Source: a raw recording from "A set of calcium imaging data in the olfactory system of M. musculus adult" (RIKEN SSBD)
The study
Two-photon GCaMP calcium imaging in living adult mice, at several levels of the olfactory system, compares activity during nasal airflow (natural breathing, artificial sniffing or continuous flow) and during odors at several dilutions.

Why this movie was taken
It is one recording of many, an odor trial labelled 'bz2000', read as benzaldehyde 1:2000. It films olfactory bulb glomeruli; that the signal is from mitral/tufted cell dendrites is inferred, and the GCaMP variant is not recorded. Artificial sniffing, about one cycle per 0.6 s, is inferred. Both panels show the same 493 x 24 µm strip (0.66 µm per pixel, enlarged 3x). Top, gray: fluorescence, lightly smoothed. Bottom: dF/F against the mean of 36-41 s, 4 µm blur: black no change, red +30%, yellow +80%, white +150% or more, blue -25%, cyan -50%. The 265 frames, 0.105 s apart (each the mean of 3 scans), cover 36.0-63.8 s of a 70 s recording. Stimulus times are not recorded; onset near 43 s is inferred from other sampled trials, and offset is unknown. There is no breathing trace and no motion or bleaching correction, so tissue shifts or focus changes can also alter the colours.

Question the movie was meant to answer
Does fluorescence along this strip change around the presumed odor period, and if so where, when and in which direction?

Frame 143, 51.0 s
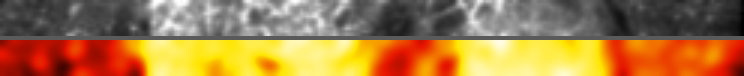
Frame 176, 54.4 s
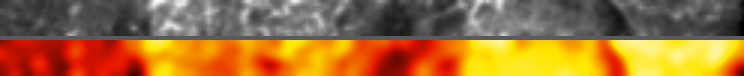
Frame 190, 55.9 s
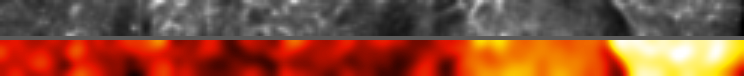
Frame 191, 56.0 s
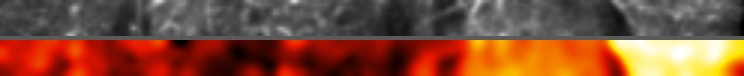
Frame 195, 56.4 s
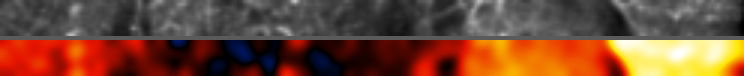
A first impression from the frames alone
Late territory swings in opposite sniff phase to the early responders. Frames, with values from the earlier notes: from its recruitment the late territory is high when the early responders are in their troughs and dips at their crests (for example dips at 54.6 and 55.3 s, a peak at 55.0 s). The opposition continues to 63.8 s, when the early drive is only a weak airflow pulse. Knowledge: different glomeruli can lock to different phases of the sniff. Inference: its persistence after the early odor excitation has ended weakens a simple model in which strong neighbours inhibit this territory on every cycle. Its own inhalation-locked inhibition, or input delayed by about half a cycle, fits better. A sniff-locked axial movement could also give an inverted rhythm.

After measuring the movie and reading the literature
Late smell territory dips when neighbours peak
In one odor recording from a mouse's smell centre, a patch that brightens late dimmed on all 19 sniffs counted during the odor just as its neighbours brightened, and one odor ending hints that each sniff briefly inhibits it, which remains untested.

The deciding experiments cannot be done here: there is no second odor offset, no change of sniff rate, no calcium-insensitive channel and no drug. What is firmly seen is a rhythm; its cause is inferred.

Each sniff brightens the early odor-responsive territories. In this recording one territory beyond the oblique line, strongly active only after about 50 s, does the reverse. It was dimmer at the early responders' crest in 19 of 19 odor cycles, by 8% and then 12% on average, against 7 of 12 cycles and 0.9% before odor. Three sub-strips agree, as does the image without gamma correction. Every pixel is inverted and the sign changes at the boundary. Averaging three scans leaves nearly six samples per sniff and treats both territories alike, so it cannot produce this.

Two corrections apply. The inversion begins about 44 s, before the strong recruitment. And it does not simply continue: at odor offset the swing falls from 12% to 2%, then recovers to 4% in 8 of 8 cycles, while the territory stays bright. Measured displacement was negligible when the swing was largest, which with this collapse argues against movement, though axial movement was not measured directly.

Inhibition and delayed excitation fit the odor cycles about equally (R2 0.56 and 0.65). They differ at the odor's end. The trough due at 55.87 s is missing: 0.277 where the trough trend gives 0.245 +/- 0.014. Fitted beforehand, an inverted copy of the early signal predicts this interval with R2 0.60; a copy delayed by 0.25 s fails with -0.53. This favours sniff-by-sniff inhibition over sustained excitation, from a single event.

Several measurements go against that reading. The weak later rhythm is better described by a delay (R2 0.30 against 0.13). The swing does not follow the early pulse cycle by cycle at 50-55 s (rho -0.08) or in the airflow movie, and with B the relation has the wrong sign at 44-50 s. The airflow movie repeats the dip, smaller and with variable phase. So neither neighbour inhibition nor its absence is shown. The first reader's argument from persistence fails, because most of the swing is lost when odor drive ends.

Territory B, still elevated after the odor, also leaves the early responders' phase. Inhalation-linked inhibition may show where tonic activity is high and phasic drive weak; this is untested.

The nearest opened paper, PMC6597857, images inhalation-linked suppression in sparse mitral and tufted cells, visible only when ongoing activity is high. What remains new is one whole, strongly excited territory doing this. The likely source paper concerns sniff-phase coding but could not be read.

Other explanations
1. Input delayed by about 0.25-0.3 s (about 30%). For: fits the odor cycles as well as inhibition and the post-odor rhythm better. Against: fails at the single odor offset (R2 -0.53). Different mechanisms during and after the odor are possible. Fading odor with a slow trend in D could mislead this test.

2. Movement (about 7%). Lacking a reference channel it is not excluded. Against: sniff-locked displacement in D was 0.015 +/- 0.011 px when the swing was 12% and 0.064 px when it was 2-4%; the swing collapses at unchanged brightness. Axial movement cannot be measured directly here.

3. Detector undershoot or scatter (about 2%). Scatter would be in phase; the jump of A1 and B at onset does not lower D, and the decay of B does not raise it.

4. Averaging, display or excerpting (under 2%). Averaging 3 scans leaves 5.7 samples per cycle and applies equally to A and D, so it cannot invert one. Clipping is 0.16% in A1, none in B or D; no-gamma analysis agrees. The gray panel, not dF/F, was measured. The 36-63.8 s excerpt hides later recovery but does not make the phase.

The first reader's claim that persistence weakens neighbour inhibition: not supported, as most of the swing is lost with the neighbours' odor drive; but per-cycle scaling is too inconsistent to support neighbour inhibition either.

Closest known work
- Nearest: PMC6597857 (2019; passages opened). Same: artificial inhalation and GCaMP6f, with phasic suppression after each inhalation in 8 of 93 mitral-cell and 5 of 240 superficial tufted-cell odor responses, in some cells also with clean air, and visible only when ongoing activity is high. Differs: sparse single cells. Left as new: a whole, strongly excited late territory that inverts on 19/19 odor sniffs and largely stops at odor offset while still bright, in one trial.
- PMC7378796 (2020; passages opened): different sniff phases of mitral and tufted cells; inhalation-linked hyperpolarization in putative tufted cells. Differs: no late or outlasting territory in the passages read.
- PMC8059884 (2021; passages opened): slowly rising, tonic and outlasting glutamate input onto glomeruli; little evidence there for suppression by lateral inhibition, which counts against a neighbour mechanism.
- PMC3610170 (passages opened): sniff-timed imaging; nothing on antiphase in the passages returned.
- PMC5179112 and PMC6367436 (abstracts only): respiration-locked inhibition; sparse lateral inhibition.
- Iwata et al. 2017: not available, not opened.

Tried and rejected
- 'Overshoot above the sniff peaks' at odor offset: withdrawn; it meets the rising peak trend.
- Swing proportional to neighbour drive: not upheld within 50-55 s or in the airflow movie, wrong sign for B at 44-50 s.
- Clean antiphase before odor: not established (7/12).
- Movement, undershoot and scatter: tests in checks.
- Gamma and clipping: tested, no effect on counts.
- Free frequency fitted to B after the odor misled phases; replaced by one clock. One registration script failed and was rerun.

